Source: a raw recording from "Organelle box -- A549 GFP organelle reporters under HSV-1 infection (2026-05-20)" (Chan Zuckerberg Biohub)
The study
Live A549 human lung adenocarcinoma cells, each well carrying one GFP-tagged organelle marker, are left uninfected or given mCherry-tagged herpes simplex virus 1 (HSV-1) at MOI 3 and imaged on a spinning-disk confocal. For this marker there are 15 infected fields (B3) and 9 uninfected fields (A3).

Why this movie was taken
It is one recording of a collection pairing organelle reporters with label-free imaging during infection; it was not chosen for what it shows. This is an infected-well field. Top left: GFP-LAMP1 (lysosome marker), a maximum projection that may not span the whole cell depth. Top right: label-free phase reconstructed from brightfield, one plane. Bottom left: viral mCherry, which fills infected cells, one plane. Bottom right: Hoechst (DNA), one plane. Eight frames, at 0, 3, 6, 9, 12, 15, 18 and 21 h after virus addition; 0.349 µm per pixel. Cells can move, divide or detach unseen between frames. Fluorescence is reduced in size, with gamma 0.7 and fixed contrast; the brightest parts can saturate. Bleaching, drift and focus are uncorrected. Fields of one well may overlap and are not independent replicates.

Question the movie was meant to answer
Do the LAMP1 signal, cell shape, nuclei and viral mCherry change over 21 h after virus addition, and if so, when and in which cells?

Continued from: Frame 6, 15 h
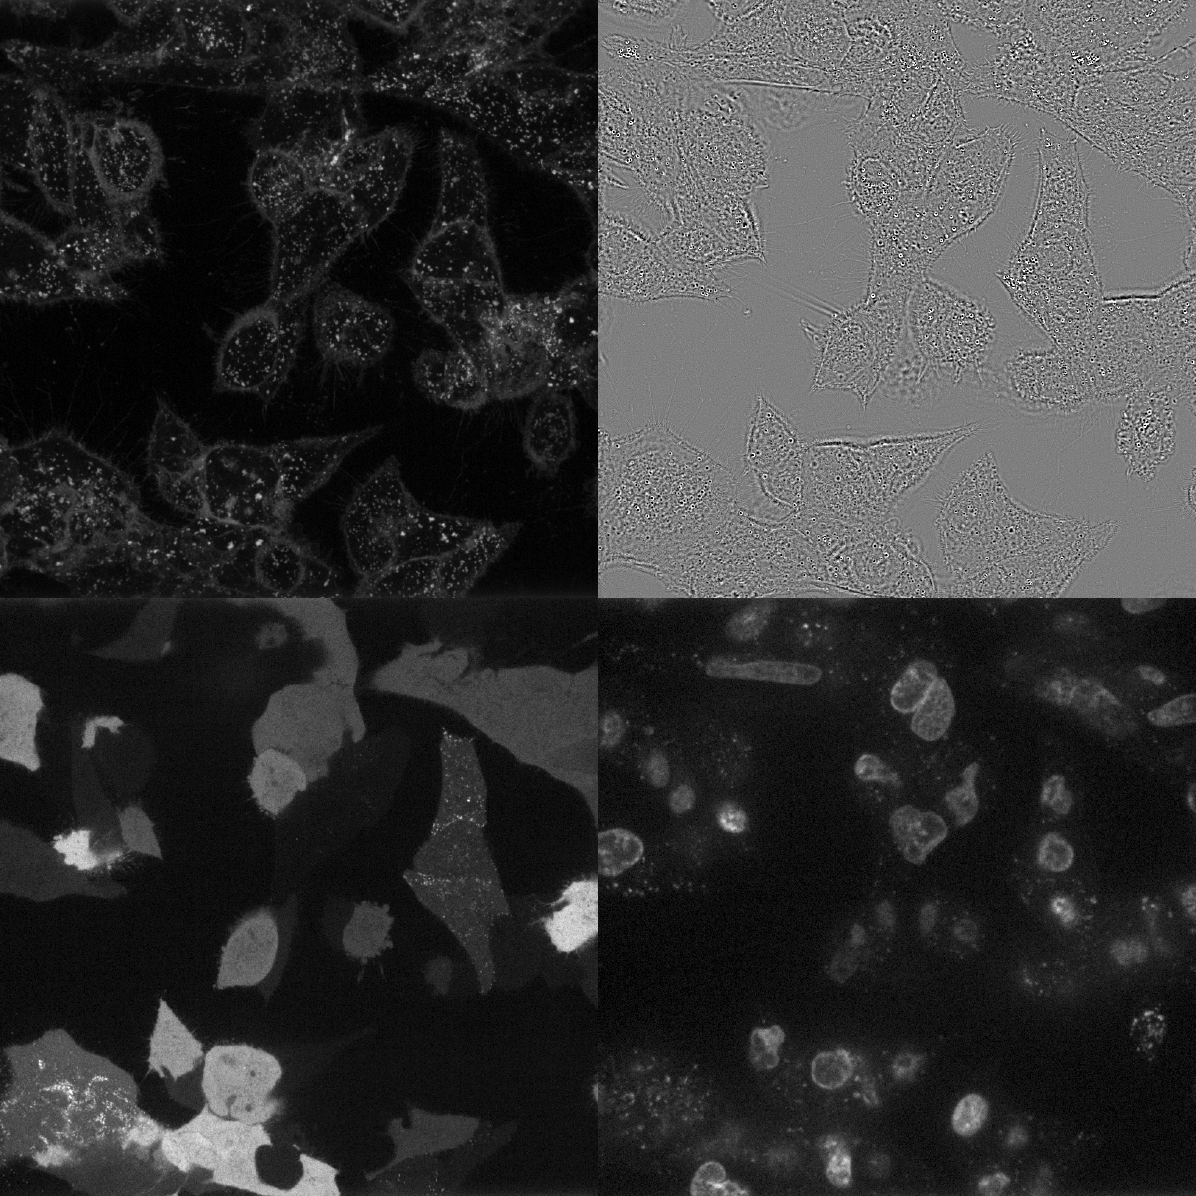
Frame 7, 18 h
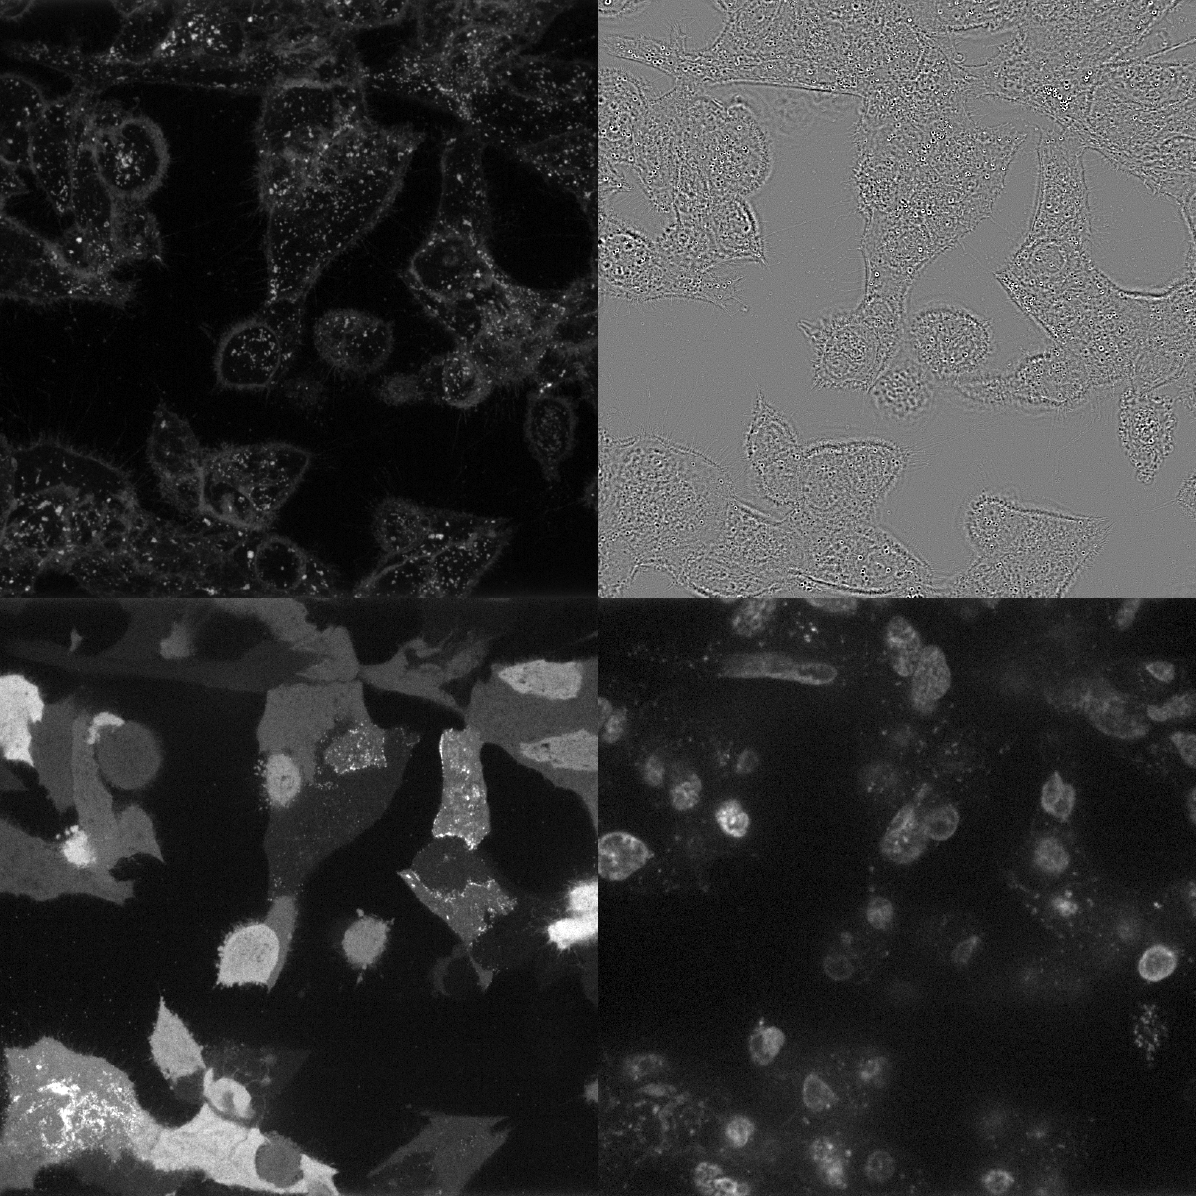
The infection is moving into a later phase in which reporter gathers in discrete structures as well as filling cells. Right of centre, mCherry has risen in two cells flanking a rounded, dimmer one, and bright specks are concentrated along their borders with it. The dimmer cell was the first of the three to express, but its signal has been nearly level since 12 h while its neighbours, then dark, have overtaken it. This order fits virus passing across the junctions, though late primary infection or internalised debris could look similar. A second speckled patch has appeared at upper centre, where a neighbouring elongated cell is only faintly positive. Scattered specks also lie on bare substrate, probably released reporter, virus or debris.

Expression also rises in cells at the left and right edges, still out of step. Low on the left, one formerly bright, broad cell is reduced to a small bright cap around its rimmed nucleus, so it has probably contracted, while a dim, lacy neighbour occupies its place; leakage or overlap remain possible.

Retraction has slowed, with bare substrate now 36% of the field: the lower-right cell contracts, and the central cell stays rounded and blebbed as its mCherry rises. In a rounded upper-left cell that has just become clearly positive, lysosomes have drawn into a tight central cluster, while the dense LAMP1 streak at upper centre has dispersed. Most lysosomes remain scattered, so there is still no uniform response.

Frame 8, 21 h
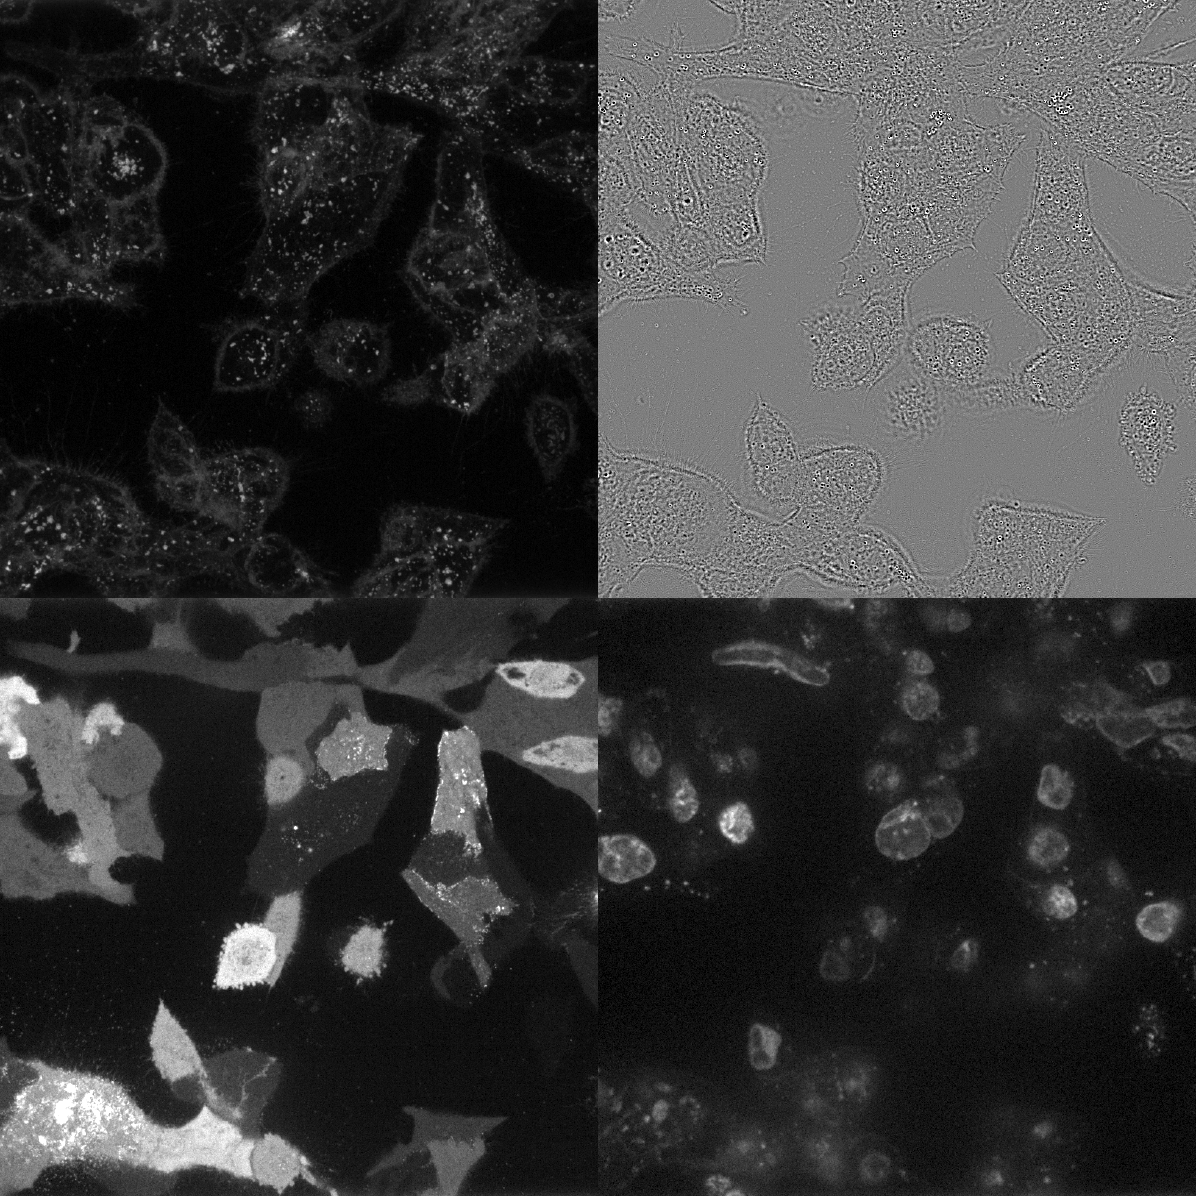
The sheet is now in mixed late infection: many A549 cells keep accumulating viral protein, but no common lysosome response has emerged. The speckled upper-centre patch and the elongated cell right of centre now fill with diffuse mCherry while keeping specks along their edges. Reporter is therefore probably made inside these cells, not only held as debris on them, although the dim cell between the flanking pair stays dim. More specks lie on bare substrate, especially near the bright low-left cells. Low on the left, the compact bright cap gives way to a narrow strip, and its nucleus is no longer in the plane; the adjoining dim cell is crossed by a branched mCherry line, so detachment, fusion or sliding are all possible.

The brightest right-edge cell is gone from its place, through detachment, leakage or movement out of view. The isolated central cell keeps blebbing, yet most cells hold on. The upper-left cell stays smoothly rounded, its lysosomes still in a tight central cluster as its mCherry rises further. Rimmed, cleared nuclei persist in the elongated upper cell and several others, and in-focus nuclei now outline a median of only about 150 µm², though a few stay large and the low ones are partly out of focus.

Elsewhere lysosomes stay scattered. Over these 21 h bare substrate has grown to 39% of the field, while uninfected, initially sparser fields closed their gaps to below 10%. Lasting retraction therefore goes with the virus-treated well, even where single cells show no mCherry.

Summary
HSV-1 delivers its genome to the nucleus, where viral genes are expressed and DNA is replicated; capsids then acquire envelopes from host membranes. LAMP1-bearing lysosomes lie among the membranes and microtubules the virus uses. Here, the A549 sheet was nearly confluent at 0 h, with scattered, small lysosomes and no mCherry. By 6 h some cells were pulling apart, when only two cells showed a trace of mCherry. About a dozen cells had clearly expressed the reporter by 9 h. By 12 h the sheet had split into islands trailing retraction fibres, and several nuclei had bright Hoechst rims and cleared interiors, probably host chromatin displaced by viral replication compartments. mCherry specks, first seen at 9 h in one cell, lined its borders by 12 h and borders between several cells by 15 h. By 21 h many cells held mCherry at very unequal levels, some had rounded or blebbed, and most remained attached. Lysosomes were coarser than at 0 h but mostly stayed scattered. Rounding followed different courses: one low cell became polygonal again before shrinking to a bright cap at 18 h, while an upper-left cell stayed rounded to the end with its lysosomes clustered.

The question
The movie and its controls answer much of it. Viral mCherry clearly changes: barely detectable in two cells at 6 h, plain at 9 h, strong in some cells at 12 h and widespread but uneven by 21 h; uninfected fields stay dark. Cell shape changes from 6 h, fastest between 9 and 12 h, in mCherry-dark as well as positive cells. Bare substrate rose from near zero to 39% of this field, and similarly in two other infected fields, while three uninfected fields closed gaps of 24–46% to below 10%. The uninfected cells began sparser and opened occasional small gaps themselves, so the wells are not perfectly matched. Rimmed, cleared nuclei appear from 9 h and are clearest at 12–21 h, often in positive cells; lobed nuclei already existed at 0 h. In-focus nuclear outlines fell from a median of about 240 to 150 µm², without such shrinkage in uninfected fields. Because HSV-1 enlarges nuclei in Vero cells [PMC6832731] and this is one plane, nuclei tilting or lifting may explain part of it. LAMP1 puncta became fewer per cell area in infected and uninfected wells alike, so that loss is probably bleaching. They became coarser only in infected fields, from about 12 h and modestly (mean area up 11–20%, against an 11–24% fall in controls), without common perinuclear collapse. Three-hour gaps limit cell tracking, and the controls tie these changes to the treated well, not to viral expression in each cell.

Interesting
First, mCherry specks align along borders right of centre. The central cell of three was positive first, at 9 h, then levelled off after 12 h; its two neighbours, dark at 12 h, were speckled at 15 h and brighter than it by 18 h. This could be junctional virus spread, since HSV-1 particles accumulate at cell contacts in other cells [PMC10883806], but late primary infection fits too; confidence is low to moderate. Capsid and glycoprotein labelling, electron microscopy and an inhibitor of viral DNA replication added after the first cells light up would test it.

Second, the large nucleus near mid-field, evenly textured at 12 h, seems to be rimmed at 15 h and 21 h, although the cell around it is nearly mCherry-dark, then still dim. Replication might precede strong reporter, or overlap or stress might mislead. Confidence is low to moderate; ICP8 staining and a viral polymerase inhibitor would help.

Third, the small, vesicle-filled cell at right carries speckled Hoechst in the same place from 0 to 21 h, first inside the sheet and then isolated by retraction. It stays attached and shows at most a trace of mCherry at the end. The specks therefore predate infection, and uninfected fields also contain cells with Hoechst specks around their nuclei, so dye stored in lysosomes or an earlier dying cell are likelier than a viral effect. The persistence is clear, its meaning uncertain; a viability dye, caspase reporter and LAMP1–Hoechst colocalisation would distinguish these.

